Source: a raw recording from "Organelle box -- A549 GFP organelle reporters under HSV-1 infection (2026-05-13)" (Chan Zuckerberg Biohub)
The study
Live A549 human lung adenocarcinoma cells, each well carrying one GFP-tagged organelle marker, are filmed uninfected or infected with mCherry-tagged herpes simplex virus 1 at MOI 3, to record organelles over time. With this marker the archive holds 9 uninfected fields (well D4) and 16 infected fields (well C4).

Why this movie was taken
It is one uninfected control field from well D4, for comparison with infected fields. Top left: GFP-tagged EEA1, marking early endosomes (maximum projection, which may not span the whole cell depth). Top right: label-free phase, one plane. Bottom left: the virus's mCherry channel, one plane; no virus was added to this well. Bottom right: Hoechst (DNA), one plane, so nuclei away from that plane may look blurred. Spinning-disk confocal; 0.352 µm per pixel; 8 frames, every 3 h from 0 to 21 h after virus was added to the infected wells. Cells can move, divide or detach unseen between frames. Fluorescence has fixed contrast and gamma 0.7; the brightest parts can saturate. Bleaching, drift and focus are uncorrected. Fields of one well may overlap and are not independent replicates.

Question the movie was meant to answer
Without virus, what do EEA1 endosomes, cells and nuclei look like over 21 h, and does anything change?

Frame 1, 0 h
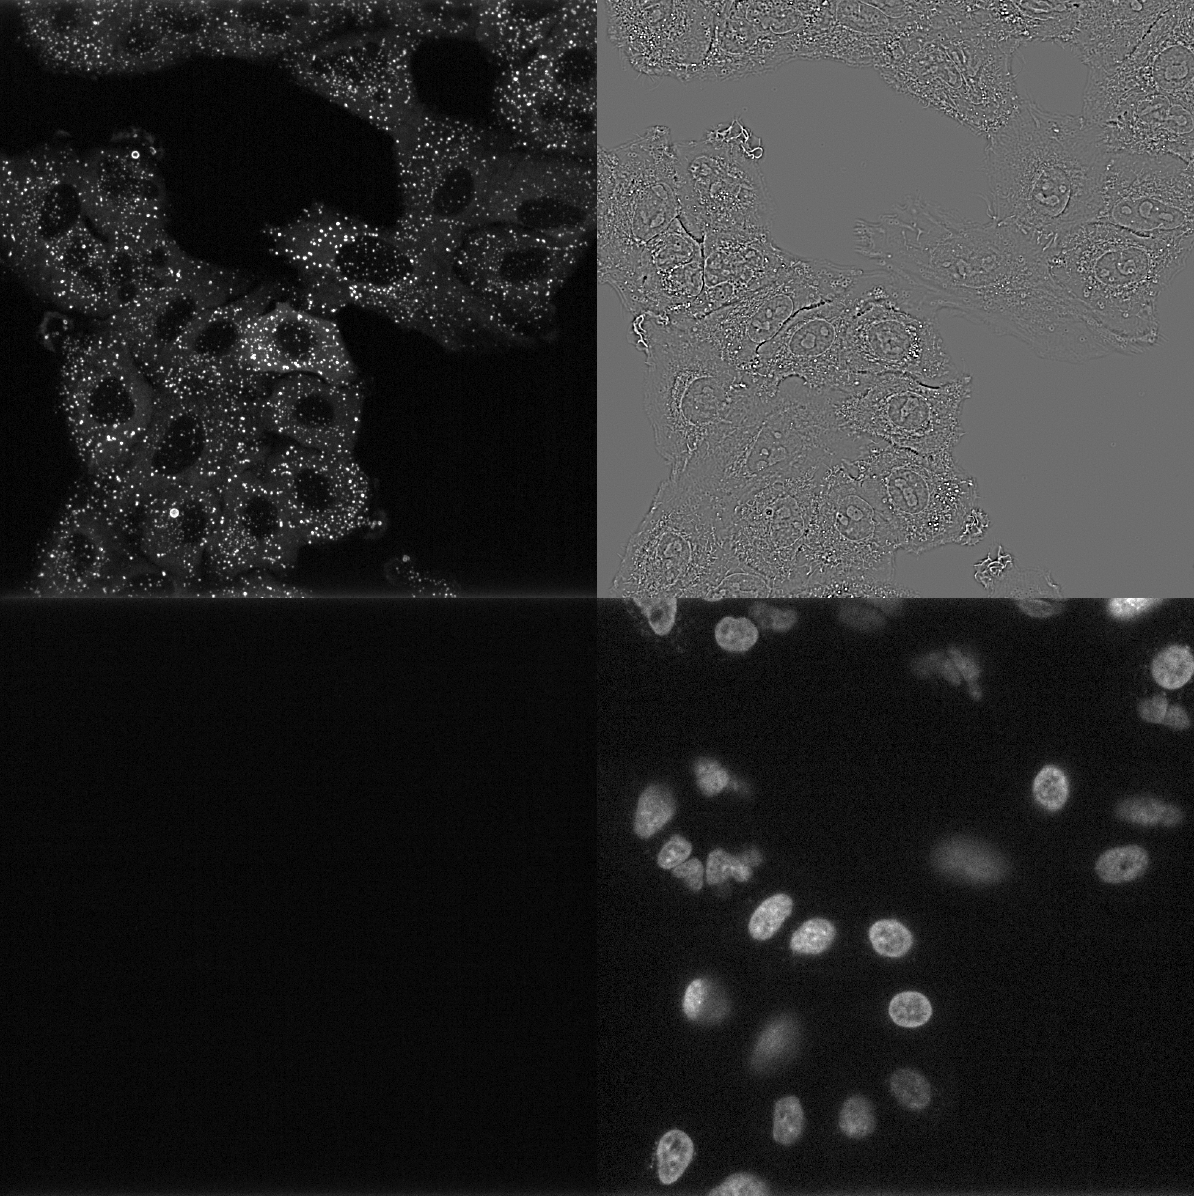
These A549 cells, a lung adenocarcinoma line of epithelial origin, grow as cohesive islands with bare substrate between them. They continually internalise membrane and cargo in vesicles that fuse into early endosomes, where cargo is sorted for recycling or degradation. From other work, EEA1 is a long coiled-coil tether that binds Rab5-GTP and the lipid PI3P on these membranes and captures incoming vesicles for fusion; it exchanges with a cytosolic pool. GFP puncta therefore report EEA1-positive membranes, and the haze between them probably reports unbound protein. HSV-1 could disturb this traffic, so this well shows what time, growth and imaging do alone.

At 0 h early endosomes are numerous and dispersed: nearly every cell holds many separate puncta throughout its cytoplasm, while nuclei exclude the haze. Puncta size and haze differ between neighbours, probably reflecting expression level. The cells are mostly in close contact; at free edges several raise folded ruffles and one has a thin, fibrous margin. Two EEA1-rimmed vacuoles about 3 µm wide are present, one just behind a ruffle. In other cells ruffles close into macropinosomes, which recruit EEA1 through PI3P [PMC4179697], so that vacuole is probably a macropinosome; the other, beside a nucleus, could be one or a swollen endosome.

Most nuclei are oval, interphase and nucleolated, with no clear mitosis; several are lobed or clustered, plausibly from earlier faulty divisions in this aneuploid line, so irregular nuclei exist here without virus. The mCherry channel is dark, as expected.

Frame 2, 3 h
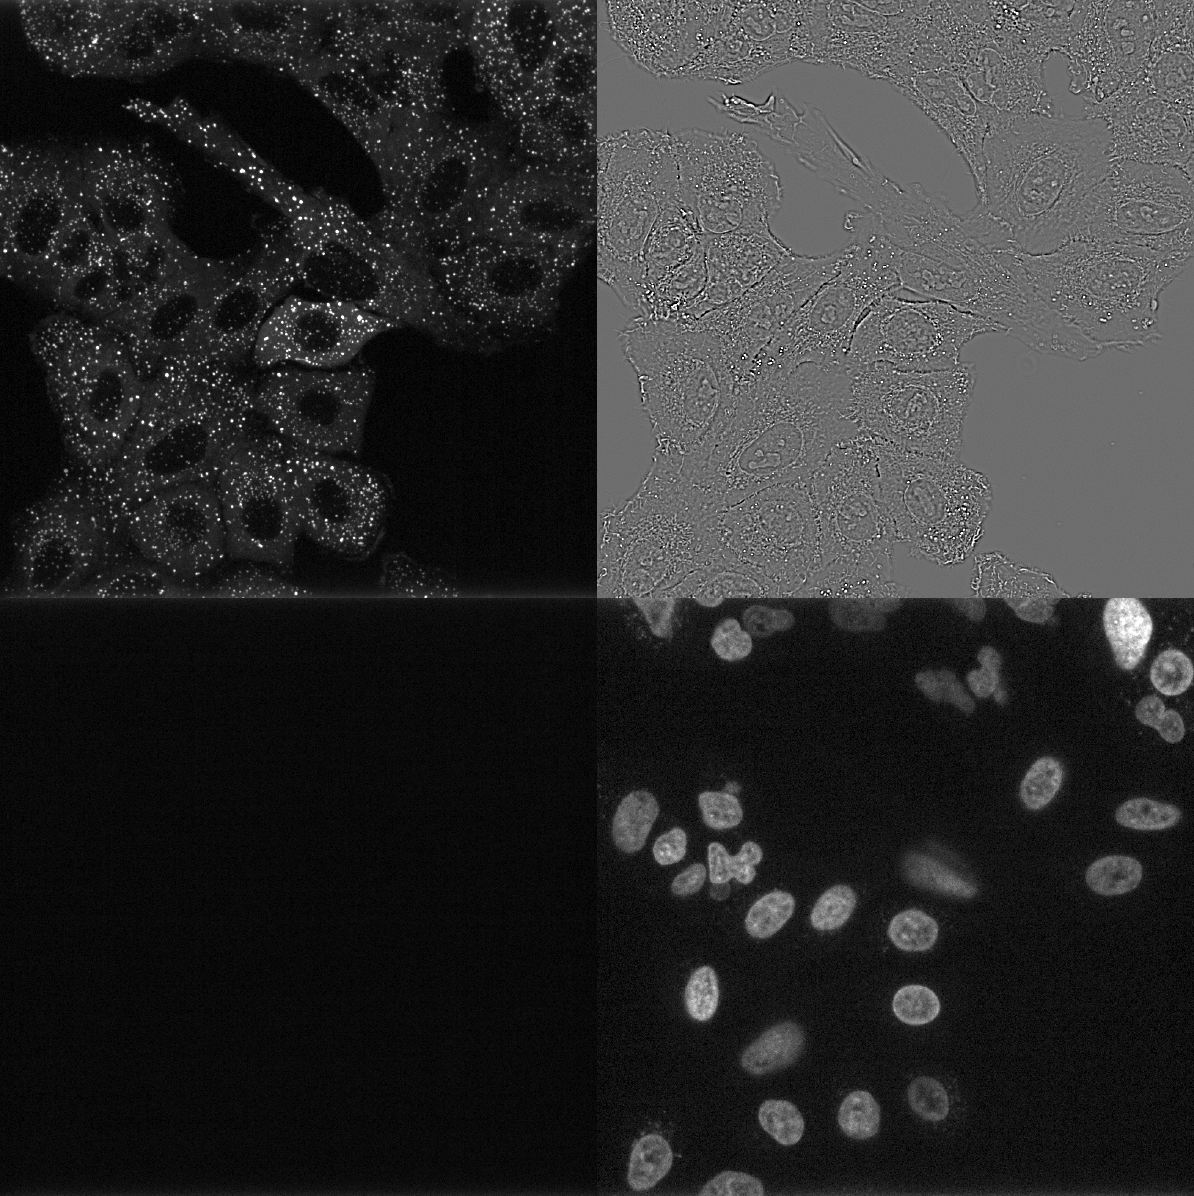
These uninfected cells are mainly moving and spreading. The cell that faced the open space with a fibrous margin has sent a long, tapering arm across it, reaching roughly 65 µm to a ruffled tip near the opposite island. Such an arm is typically driven by actin assembly at the tip and by adhesions. Large EEA1 endosomes fill the arm, while the blurred nucleus stays in the cell body; microtubule transport or cytoplasmic flow probably carries them outward. Neighbouring cells narrow the small gap in the upper island, and several ruffled margins have smoothed into broader edges.

Elsewhere, EEA1 puncta remain numerous and scattered. The two EEA1-rimmed vacuoles are no longer seen, so they may have shrunk, matured and lost EEA1, or moved. The cell with the strongest EEA1 haze has shifted and drawn one side into a taper, but its area and haze have hardly changed, so its endosomal system appears steady while its shape adjusts.

Lobed nuclei persist, no mitosis is evident, and sharper nuclear detail probably reflects focus. The mCherry channel stays dark.

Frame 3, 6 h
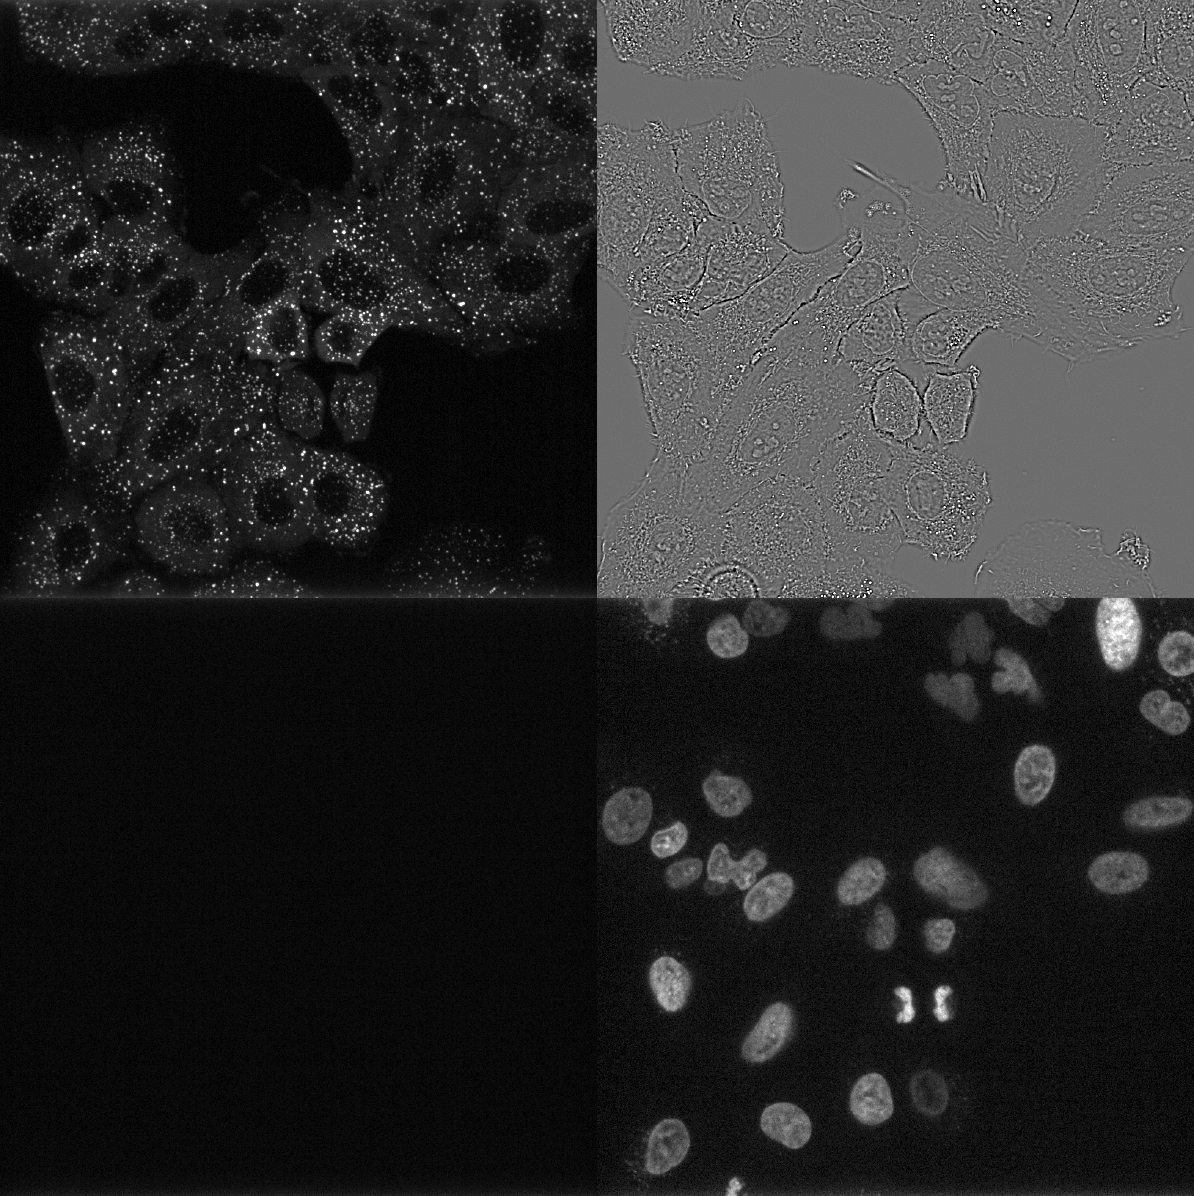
The uninfected cells are now proliferating. The cell with the strongest EEA1 haze, still in interphase at 3 h, has divided into two smaller cells with decondensed nuclei, so its whole mitosis fell between frames. Its neighbour below, also in interphase at 3 h, is in telophase: two condensed, parallel chromatin masses lie in daughters already separated by a cleft, so cytokinesis is well advanced. A rounded cell with condensed chromatin at the lower edge is probably mitotic too.

Both finished daughters carry bright EEA1 puncta, as their parent did, showing that each inherited early endosomes. The telophase pair has finer puncta than its parent had, and fewer bright ones. In other cells RAB5-positive endosomes become fewer as mitosis proceeds [PMC4756281], which would fit, though the rounded daughters may also extend beyond the projected depth.

The long arm has retracted, leaving a thin strand and small remnants, probably because its tip adhesions failed to hold against actomyosin tension. EEA1 endosomes now crowd the cell body, whose nucleus looks broader. Other cells keep scattered puncta and lobed nuclei persist; mCherry stays dark.

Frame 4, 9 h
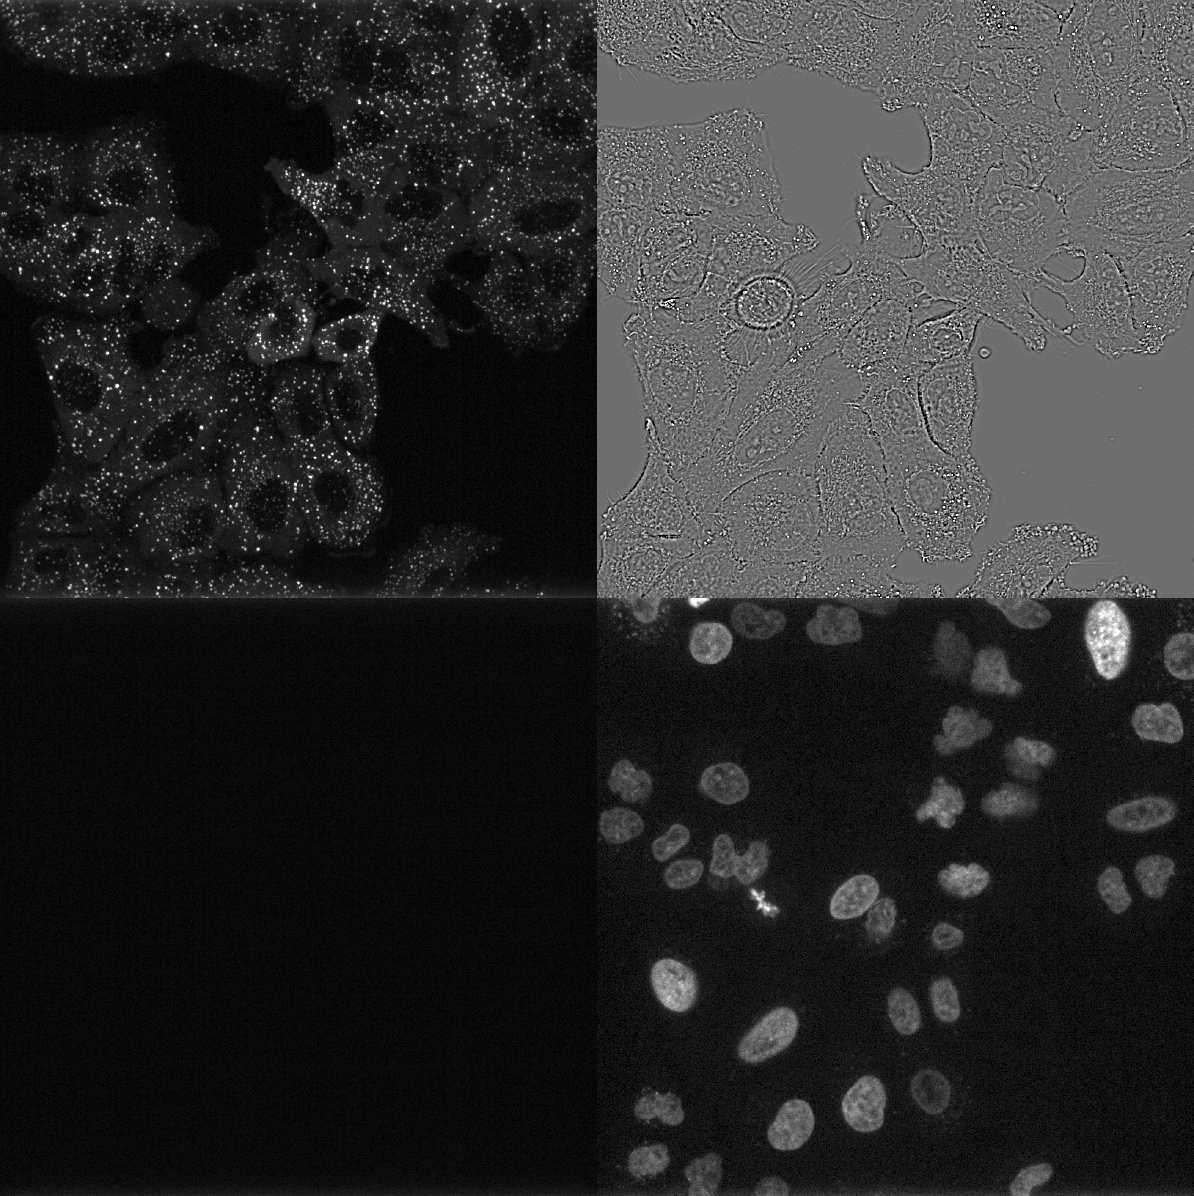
The uninfected cells have gone through a burst of division, mostly unseen between frames: visible nuclei rise from about 36 to 45. On the right, two smaller nuclei replace one large oval nucleus. In the upper left island two nuclei lie where one large one was, in the lower left a new boundary separates two nuclei in place of one, and in the upper central sheet six nuclei fill a region that held four, two of them divided by a new boundary. Most of these are probably divisions, although cells can also have moved in.

The telophase pair has completed division. Its daughters have respread with oval nuclei and regained more bright EEA1 puncta, clearly in one and slightly in the other, which supports a temporary mitotic change. A cell that was in interphase at 6 h has rounded, trailing retraction fibres, with chromatin condensed into an irregular bar, consistent with prometaphase or metaphase. It shows few EEA1 puncta on an even haze that is no stronger than before, so EEA1 may have left some membranes, or endosomes in this taller cell may lie outside the projected depth.

Nearby, a broad cell has narrowed, gaps have opened in the sheet, and its nucleus now looks creased, probably because spreading tension fell. Irregular nuclei may therefore partly reflect cell shape. Another neighbour extends an EEA1-rich protrusion into open space. The mCherry channel stays dark.

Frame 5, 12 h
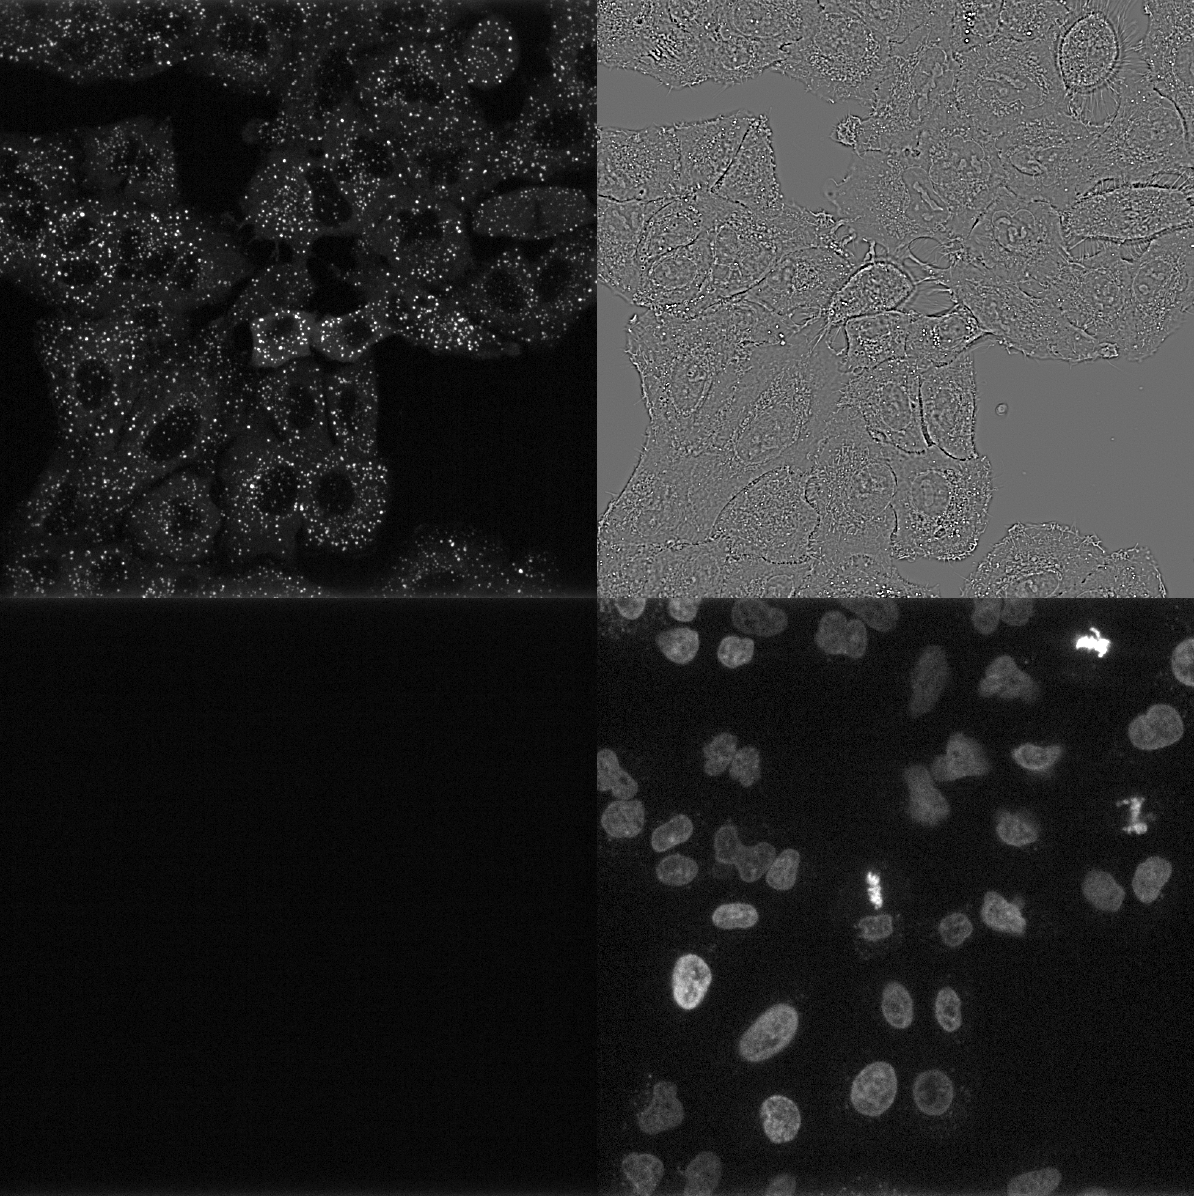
Division continues in this uninfected field, and three cells are caught in mitosis at once. The cell that rounded at 9 h has divided, and its two daughters have oval, decondensed nuclei, with scattered EEA1 puncta restored as they respread. In the upper left island, two small adjacent nuclei and a new cell boundary replace one larger nucleus, so that cell probably divided between frames too.

All three mitotic cells were in interphase at 9 h. One holds a compact plate typical of metaphase; the upper right cell is rounded on radiating retraction fibres; a third stays elongated with an irregular, H-shaped figure, either unaligned chromosomes or bridged segregation. Their early endosomes do not behave alike. The elongated cell has finer, dimmer puncta than before and the metaphase cell somewhat fewer bright ones, but the upper right cell keeps many distinct, bright puncta, with a stronger haze that rounding could explain. Loss of EEA1 puncta is therefore not a constant feature of mitosis here.

On the right, the daughters noted at 9 h have smoother, broader nuclei, and spreading cells have closed the nearby gap, while new gaps open in the centre beside the metaphase cell. mCherry stays dark.

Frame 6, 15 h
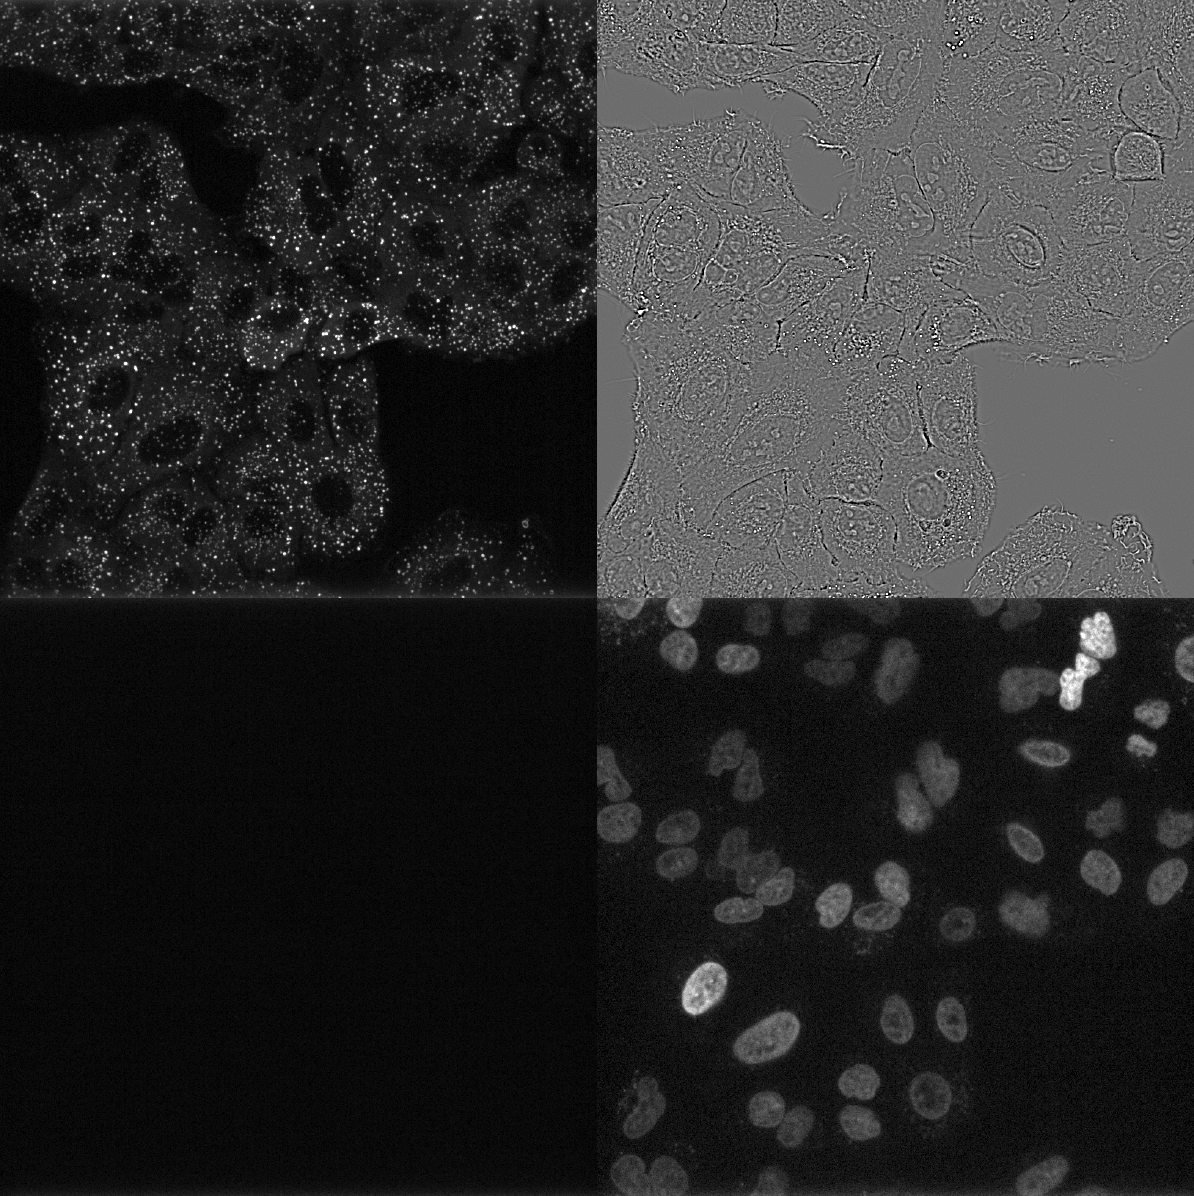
All three mitoses seen at 12 h appear to have ended in division. The metaphase cell has left two smooth nuclei, and the cell with the H-shaped figure two well-separated, lumpy ones with no visible bridge. The upper right cell has produced bright, lobed nuclei, one dumbbell-shaped. That lobing so soon after division supports an origin in imperfect chromosome segregation or nuclear reassembly, although young nuclei may still smooth out.

Just below, a large, lobed interphase nucleus has given way to two small, compact chromatin masses in adjoining cells, probably late telophase. Paired smaller nuclei in the lower island and along the upper edge suggest more divisions between frames.

The metaphase cell's daughters carry distinct EEA1 puncta, but the daughters of the cell with the H-shaped figure still have fine, dim ones although they have respread. Recovery of bright endosomes is therefore uneven, which could reflect its timing or each cell's own EEA1 level. The spreading cells have closed the small central gaps and narrowed the cleft between the islands, making a more continuous sheet. At lower right a cell raises a folded ruffle holding an EEA1-rimmed ring, probably a macropinosome formed from it. mCherry stays dark.

